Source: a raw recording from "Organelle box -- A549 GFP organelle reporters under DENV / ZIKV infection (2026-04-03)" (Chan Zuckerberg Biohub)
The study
Live A549 human lung adenocarcinoma cells, each well carrying one GFP-tagged organelle marker, were imaged in 3D every 6 h on a spinning-disk confocal, either uninfected (two replicate wells) or infected with Dengue or Zika virus. The collection allows organelle appearance and cell state to be compared between these conditions over time.

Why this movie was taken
It is one uninfected control field, well B3, among 17 control fields with this marker (wells A3, B3); 9 Dengue and 9 Zika fields share its layout and fixed contrast. It was not chosen for what it shows. Left: GFP-tagged PNPLA2, a marker for lipid droplets, as a maximum projection that may not span the whole cell depth (gamma 0.7; brightest parts can saturate). Right: label-free phase of the same field, one plane, reconstructed from brightfield. 0.352 µm per pixel. Only 4 frames, at 0, 6, 12 and 18 h after the first frame; cells can move, divide or detach unseen between them. No correction for bleaching, drift or focus was added. Fields of one well may overlap and are not independent replicates.

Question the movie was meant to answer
Without virus, how do the PNPLA2-GFP signal and the number, shape and arrangement of the cells compare across the four time points, if they change at all?

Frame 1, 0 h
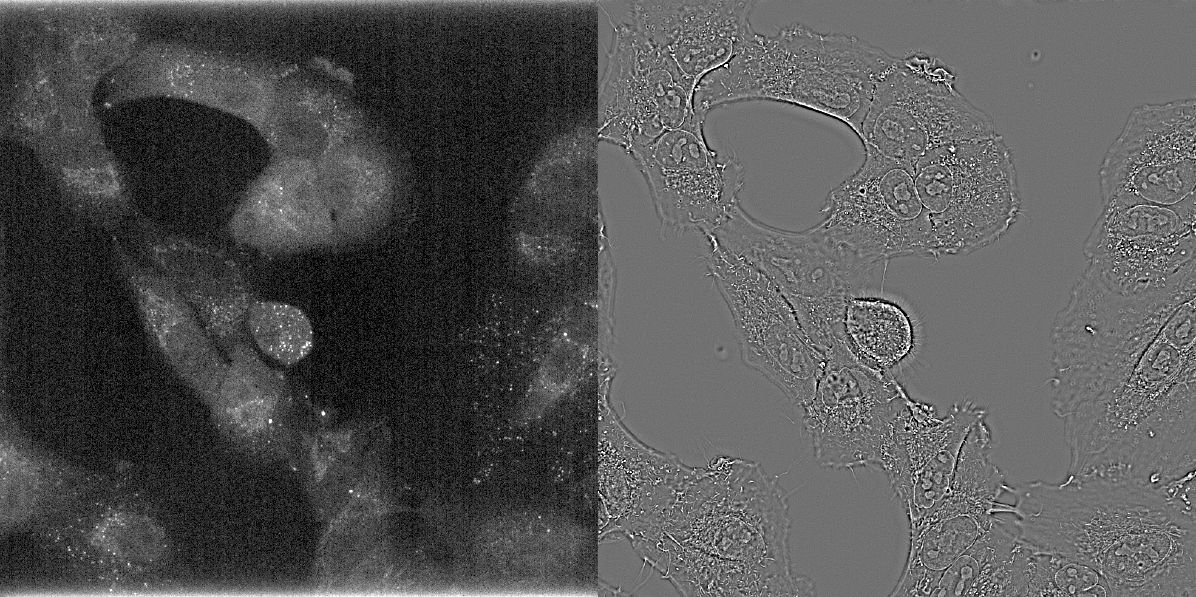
These A549 cells carry GFP on PNPLA2 (ATGL), the lipase that cuts the first fatty acid from stored triglyceride. From other work, PNPLA2 binds lipid droplet surfaces, where ABHD5 activates it and G0S2 restrains it, so cells can release fatty acids for oxidation or membrane synthesis. Dengue virus is known to draw on host droplet lipid; this uninfected field shows what the cells do without that demand.

At the start, the cells form a subconfluent, branching epithelial patchwork. Most are flat and well spread, with intact nuclei, distinct nucleoli and granular cytoplasm, and they join in strands around cell-free spaces that leave room to migrate and divide. PNPLA2-GFP is weak and mostly diffuse, with small puncta beside nuclei and, in one cell of the group across the large gap, scattered through a broad, thin region. The puncta are probably lipase-coated droplets, while the haze suggests a cytosolic or ER pool; without a lipid dye, neither is proven. Diffuse signal differs between neighbours, through expression or thickness.

One cell has rounded up, trailing fine fibres that probably still tether it to the substrate, with many bright puncta. It may be entering mitosis or detaching; no chromosomes are resolved, and rounding itself stacks more droplets into the projection.

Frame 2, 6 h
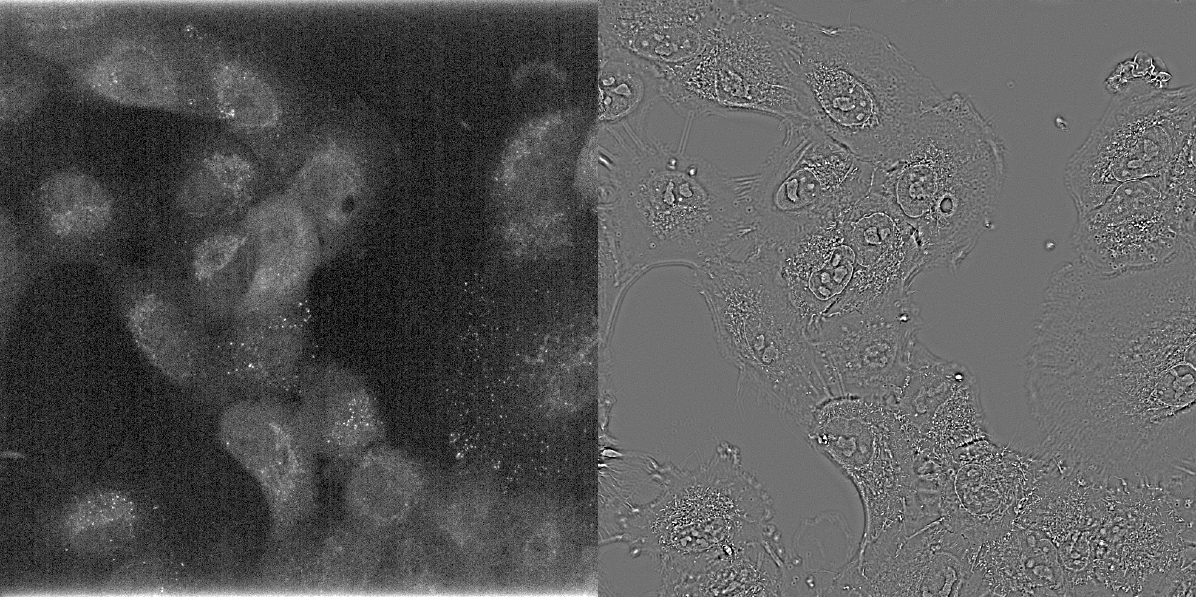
Migration and respreading have reorganised the sheet: cells now occupy most of the former enclosed gap, with a broad, flat cell and its neighbours spanning it on thin lamellae. Nuclei in view number about the same as at 0 h, roughly 24, while the area covered by cells has grown, so crawling and spreading fit better than division as the main cause, though individual paths cannot be followed across 6 h.

The rounded cell is gone. Near its former site lies a flattened cell with bright, dispersed PNPLA2 puncta, and a neighbour also carries a cluster. Probably the rounded cell respread, perhaps after dividing and sharing its droplets; detachment and replacement remain possible.

PNPLA2-GFP still combines haze with fine puncta, the haze lying around nuclei and fading in thin lamellae, but bright puncta are now sparser: about 9 per 1000 µm² of cell area against 12.6 at 0 h, or 11.6 leaving out the rounded cell. The remaining puncta are as sharp as before, which argues against simple defocus; droplet use, spreading of a similar stock over more cell area, or lipase leaving droplets could each explain it. Across the large gap, the broad, thin cell keeps its scattered peripheral puncta, while its nuclear region, a narrow, bright ridge at 0 h, has flattened. One cell in the central group has a round body beside its nucleus that excludes PNPLA2-GFP, probably a vacuole or engulfed material.

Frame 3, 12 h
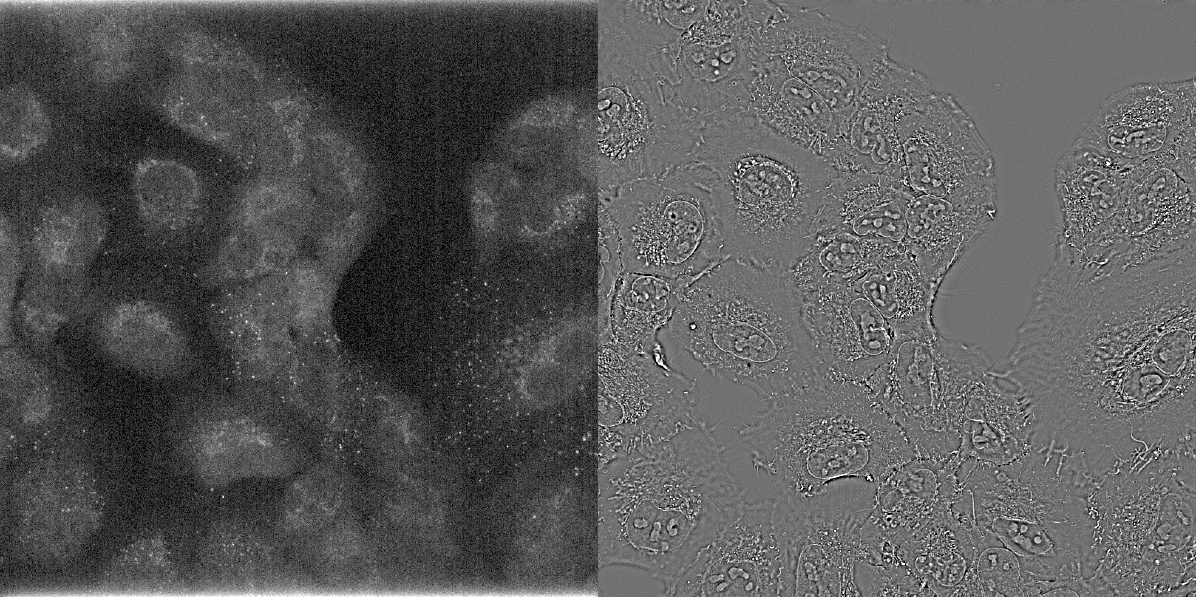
The sheet is closing its gaps: the cells now fill most of the space on the side away from the large gap. The strand below and the broad, thin cell already touched at 6 h; now their contact has lengthened, so that the closed end of the large gap has advanced by nearly 30 µm, like a zipper. Clearly more nuclei lie in view, about 34 against roughly 24 at 6 h, several in close pairs, and the group beyond the gap shows three where two were evident. Division probably contributed alongside crawling in from outside, but no mitotic figure is caught. In the central group, crowding packs nuclei together, while border cells still spread wide lamellae.

PNPLA2-GFP haze shows no clear fall, and bright puncta per cell area stay close to their 6 h level. The pattern varies by cell: one well-spread cell has a ring-like perinuclear signal, while central cells carry dispersed bright puncta. The broad cell keeps its scattered puncta for a third time point. Both of its adjacent nuclei are now fully in view; the pair was already present at 0 h and partly cut off by the edge at 6 h, so this is probably one binucleate cell rather than a new division, though two overlapping cells remain possible. Lipase distribution thus differs strongly between neighbours at similar crowding. The signal-excluding body is no longer evident.

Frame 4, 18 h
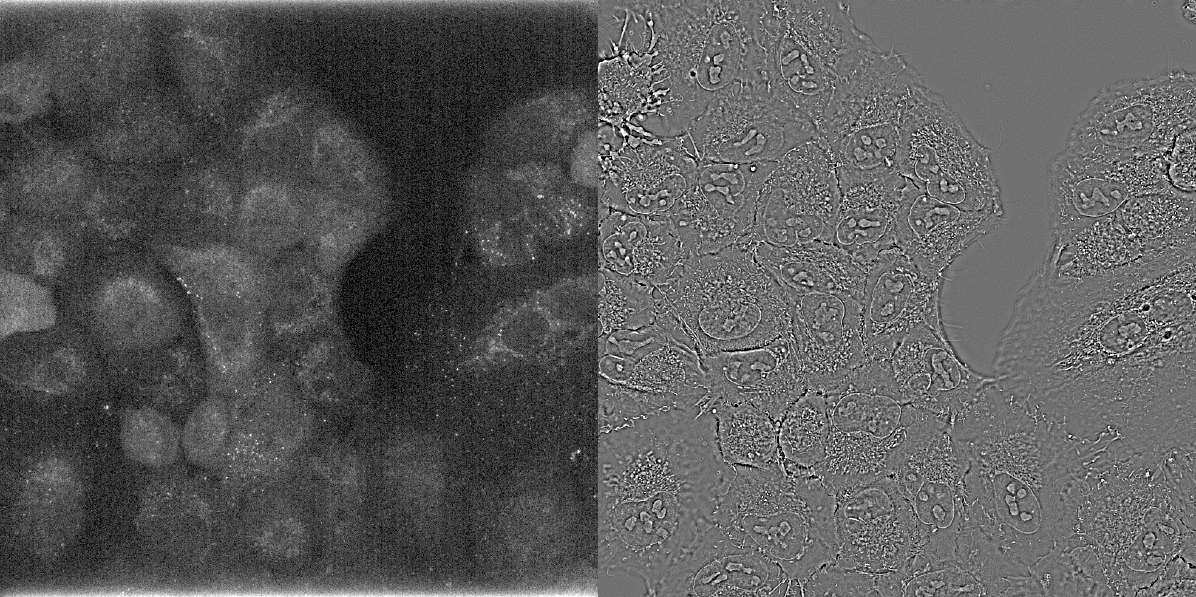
The uninfected sheet has become nearly confluent on the near side of the large gap. Cells fill the remaining small spaces there and pack into more compact, polygonal shapes, with about 38 nuclei in view, while the large gap persists and its closed end has hardly moved since 12 h. Two small, abutting cells with similar, even PNPLA2-GFP haze in the lower central group are probably recent daughters, though their division went unseen. A cell cut off by the edge beyond the gap is rounded, and one at the opposite edge is contracted with spiky processes; either could be dividing, retracting or dying.

PNPLA2-GFP haze shows no general fall with crowding, but bright puncta are a little sparser again, about 7.5 per 1000 µm² of cell area against 12.6 at 0 h. One cell near a field edge has strong, diffuse signal, suggesting more soluble lipase or greater thickness, while a wedge-shaped central cell carries puncta along one border. Across the gap, the broad cell keeps its thin region and its two nuclei, which makes replacement by another cell unlikely, but bright puncta in the thin region have thinned to a little over half their 12 h density. Lipase signal there now rims the nuclei in a narrow, dense cell body, much as that body was shaped at 0 h. The droplets may have moved inward or been used up, or the lipase may have shifted to perinuclear ER; the frames cannot separate these.

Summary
PNPLA2 (ATGL) works at lipid droplet surfaces, where, from other work, ABHD5 activates it and G0S2 restrains it (PMC7316345), so that stored triglyceride yields fatty acids for energy or membranes. This movie shows where the lipase lies, not its activity. At 0 h, the uninfected A549 cells form branching strands around open spaces, and one rounded cell carries many bright puncta. By 6 h, cells have spread across the former enclosed gap with little change in nuclear number, and the rounded cell is gone, probably respread, possibly after dividing. By 12 h, clearly more nuclei are present, several in close pairs, and the sheet has closed further, zipping up one end of the large gap. By 18 h, the cells are nearly confluent and more compact on the near side of that gap, which persists. Division and inward crawling probably both contributed, but no mitotic figure was caught. PNPLA2-GFP remains a weak haze with fine puncta throughout, its arrangement differing between neighbours, while bright puncta become sparser.

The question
The movie answers partly. Cell number and arrangement change clearly: by rough count, nuclei number about 24 at 0 and 6 h, 34 at 12 h and 38 at 18 h, and cells go from covering about 70% of the field to about 90%. Cells go from mostly broad to more compact and polygonal, best seen comparing 0 and 18 h. The PNPLA2-GFP haze shows no clear fall, but bright puncta per cell area drop by about 40%, from 12.6 to 7.5 per 1000 µm², most of it in the first 6 h. Three other uninfected fields, from both wells, fall in the same direction by about 20–60%, so the drop is not peculiar to this field. Puncta stay equally sharp, which makes simple defocus unlikely; spot bleaching, a change in the depth sampled and cell turnover are not excluded. The movie cannot test viral effects.

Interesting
1. Bright puncta thin out as the sheet fills, and the broad cell beyond the large gap shows it locally: its thin region keeps scattered puncta at 0–12 h and loses nearly half their density by 18 h, while signal rims its two nuclei. Cells may burn stored triglyceride, share droplets at division, or move lipase from droplets to the ER. The fall is measured, the cause a guess. Lipid dye, an ATGL inhibitor, fresh fatty acid and imaging every few minutes would separate these.

2. Diffuse PNPLA2-GFP differs between neighbours, and at 18 h two small abutting cells share similar haze. Sisters may inherit similar lipase levels. The variation is clear, the kinship only probable. Lineage tracking with a volume marker would separate expression from thickness.

3. Cells bordering gaps form smooth, concave edges, at the enclosed gap at 0 h and along the large gap at 12 and 18 h. In other epithelia, concave edges favour actomyosin purse strings and convex edges lamellipodia (PMC12527913), so tensioned arcs could span adhesions here. The shape is clear, the mechanism a guess. Actin and myosin imaging, laser cutting or myosin inhibition would test it.

